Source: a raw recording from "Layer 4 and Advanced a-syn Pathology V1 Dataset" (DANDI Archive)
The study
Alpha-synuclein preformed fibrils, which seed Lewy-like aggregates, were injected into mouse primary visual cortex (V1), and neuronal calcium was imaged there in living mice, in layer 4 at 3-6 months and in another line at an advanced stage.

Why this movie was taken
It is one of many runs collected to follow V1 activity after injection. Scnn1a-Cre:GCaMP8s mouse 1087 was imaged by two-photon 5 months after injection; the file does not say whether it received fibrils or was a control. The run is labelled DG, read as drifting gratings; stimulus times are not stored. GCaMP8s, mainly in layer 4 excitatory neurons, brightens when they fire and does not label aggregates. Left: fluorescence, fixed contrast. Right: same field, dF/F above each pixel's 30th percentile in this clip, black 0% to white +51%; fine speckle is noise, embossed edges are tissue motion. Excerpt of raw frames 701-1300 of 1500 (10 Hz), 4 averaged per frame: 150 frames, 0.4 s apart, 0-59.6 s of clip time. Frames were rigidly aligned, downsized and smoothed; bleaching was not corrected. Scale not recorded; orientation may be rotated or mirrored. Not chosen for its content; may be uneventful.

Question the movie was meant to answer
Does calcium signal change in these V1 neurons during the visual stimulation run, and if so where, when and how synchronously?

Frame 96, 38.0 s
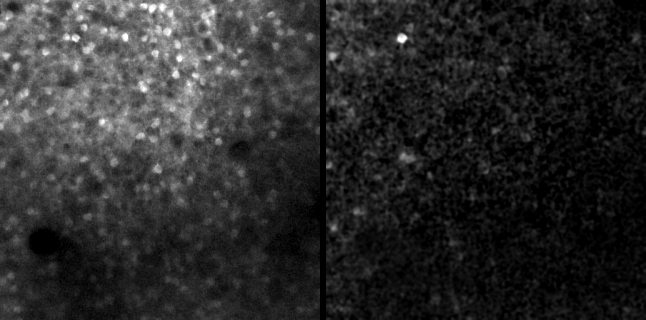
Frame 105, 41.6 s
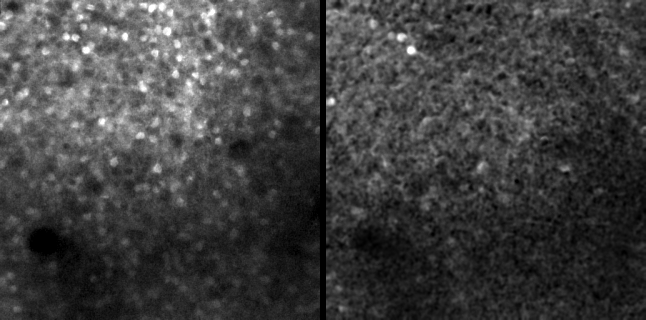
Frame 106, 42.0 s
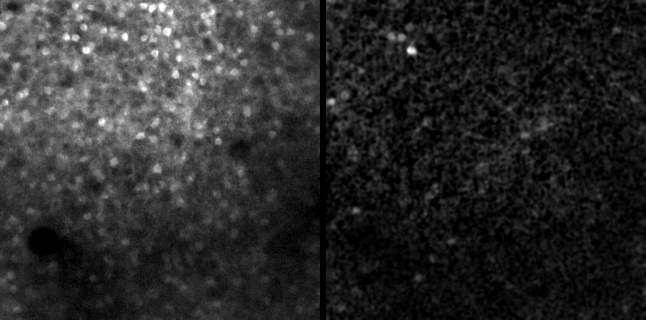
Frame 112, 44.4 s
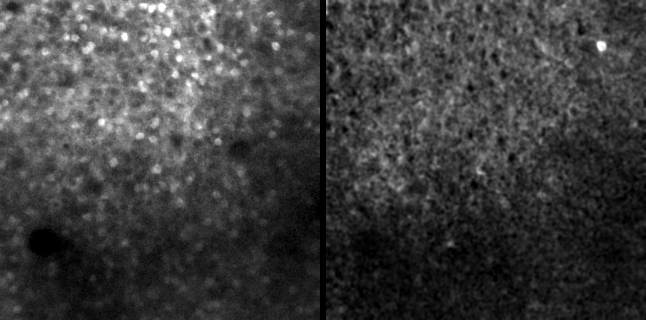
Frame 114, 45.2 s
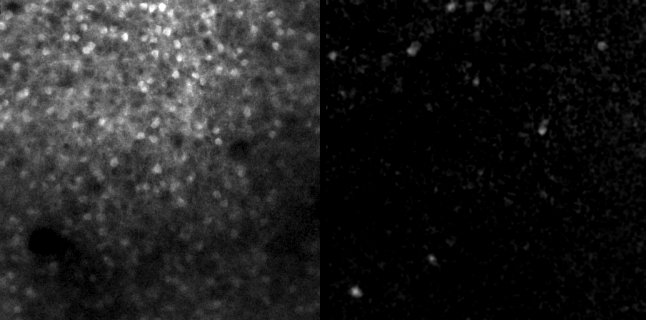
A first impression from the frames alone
A neuron inconspicuous for the first half stays detectable for about 25 s. Seen: this soma does not stand out on the sheets before 32.0 s. At the same position it is detectable, strongly or faintly, in many later frames (32.0, 34.0, 35.6, 38.0, 38.8, 42.0, 47.2-47.6, 49.2-57.6 s), with large bursts on top. It is not shown at every intervening time. It survives field-wide dimming, so its signal is not simply background. Inference: a lasting change in excitability, a sustained tuned or state-dependent input, or slow calcium handling. The onset precedes the main displacements after 46 s, which argues against the cell only then moving into view. Whether this relates to injection cannot be told.

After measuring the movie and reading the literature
Quiet neuron starts firing in separate bouts
One brain cell that showed no clear activity for 32 seconds then lit up in several separate bouts, twice returning fully to its resting brightness, which looks like ordinary on-and-off firing although its cause could not be tested.

The deciding tests cannot be run: there are no stimulus times, running or pupil records, and no raw frames outside 701-1300. What follows is one cell in one minute.

The soma above-left of the vessel is real and quiet at first. Its ring-subtracted level is flat (105.6 ± 13.2 units) until frame 81, 32.0 s, when it jumps to 307, by 42% against a maximum of 13% in 315 other somata. It does not stay on. It fires in bouts: 32.0-36.8 s, a weaker one to 40 s, a brief event near 42 s, and a strong group from 46.4 s to the clip end. In between it is back at its quiet level at 40.0-41.2 s and 45.2-46.0 s. This meets the baseline half of the first reader's refutation test; the other half, earlier bursts of the same size, is not met in this excerpt. The sheets showed uneven samples and so suggested continuity.

Could processing have made it? Averaging four frames and rigid alignment cannot create a 42% rise in one soma. The excerpt could create the apparent "first half": activity before raw frame 701 is unseen. The dF/F panel's baseline does not matter, as I used the fluorescence panel. Movement does not explain the onset: no focus step, no added motion, same pixel. The late bouts are less clean: motion nearly doubles, focus falls slightly and neighbours vary by up to 20%. Population activity also doubles then (0.07-0.09 to 0.15), which suggests a state change (inference).

Calcium handling looks normal: half-decay 1.2 s, clip median 1.1 s, 11 of 34 sites slower. The last bout decays slowly, on overlapping rises.

How unusual is the silent start? Seven of 34 active sites here begin after 30 s, and such sites occur in all five other movies. Among highly active sites it is 22 of 202. Measurements against a plain random reading: this cell's later gaps never exceed 4.4 s, and only 2.7% of shifts of its own activity give so long a silent start; late starters exceed the shift expectation in two of six movies. Bouts are therefore clustered, in this cell and probably across others, by something unmeasured: stimulus order or behavioural state are the likely candidates. Sites are peak-selected, not curated.

The nearest known result I opened is rate change over tens of seconds with arousal (PMC6458908); locomotion responses in layer 4 are also known (PMC5030095). Nothing general is left as new. Fibril-linked hyperactivity exists elsewhere but injection here is unknown. Of the reader's three readings, input- or state-driven activity survives; lasting tonic change and slow calcium do not have support. I score it low.

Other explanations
1. A change in excitability or bout probability at 32 s (about 5%). For: one 32 s silence, then gaps of at most 4.4 s. Against: baseline recovers fully; 22 of 202 equally active sites elsewhere also start late. A single 60 s excerpt cannot exclude it.
2. Slow calcium handling (about 2%). Against: typical half-decay for the clip; the 34.8 s bout falls to 0.42 by 0.8 s and 0.15 by 2.4 s. But the 54.0 s bout is still 0.47-0.65 after 2.4-3.2 s, on overlapping rises; spikes were not inferred, and resolution is 0.4 s.
3. Axial movement or focus (about 4%). Against for the onset: no focus step at 32 s (0.9708 to 0.9705, cell masked), no added motion (0.23 px), same pixel, 22 neighbours do not rise together (median -1.7%, range -5.9 to +5.5%). For, late bouts only: motion rises to 0.41 px, focus index falls to 0.964 at 49.6-58.4 s, signal and focus correlate -0.40 and signal and motion +0.34 after 46 s, and neighbours then range from -20 to +15%.
4. Arousal or locomotion driving the late bouts: a sub-case of the main explanation, untested. For: whole-clip motion correlation 0.56 (0 of 2,000 shifts). Against: 0.01 over 0-46 s, so it says nothing about the onset; population correlation 0.26, p=0.10.
5. Another overlapping cell or neuropil (about 4%). The ring is flat and the (214, 37) blur adds little; an overlapping cell cannot be excluded.
6. Fibril effect: untestable, injection unknown.
Remainder (about 5%): unspecified.

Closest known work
Nearest, opened in passages: PMC6458908, mouse frontal neurons change rate over tens of seconds, largely with arousal. Same: timescale. Differs: electrodes, frontal cortex, hours of recording. Nothing general is left as new here; only one further example without behaviour data.
PMC5030095 (passages): layer 4 V1 excitatory cells, GCaMP6f, locomotion responses similar to layer 2/3. Same layer and region; running was measured.
PMC8643497 (passages): fibril-seeded mouse S1, layer 2/3, more and larger transients, with controls. Differs: area, layer, injection site, age; population statistics.
PMC5289925 (passages): V1 neurons differ stably in locomotion modulation.
PMC10060165 (passages): GCaMP8s in mouse V1 with gratings; that the bouts here are repeated spikes is inference.
PMC7018721 (abstract only): sparse, variable V1 responses.

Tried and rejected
Continuous 25 s elevation: rejected, baseline recovered. My own first wording, that equal numbers of early- and late-silent sites are what chance bouting gives, was tested and withdrawn: 2 of 6 movies exceed the shift null. Slow decay: not favoured against active sites. Drift, focus and bleaching: do not explain the onset; late bouts less clean. Stimulus locking: strongest population periods 20, 4, 15, 30, 12 s, not interpreted without stimulus times. The circular-shift motion p is nominal, since both signals rise late. An unmasked focus index dipped to 0.90 at 50 s; with the bright cells masked, the minimum is 0.946 at 8.8 s. Following the cell to another session: fields differ. Spike inference: not run. Site counts differ by 1-2 between checks because the first frame was handled differently.

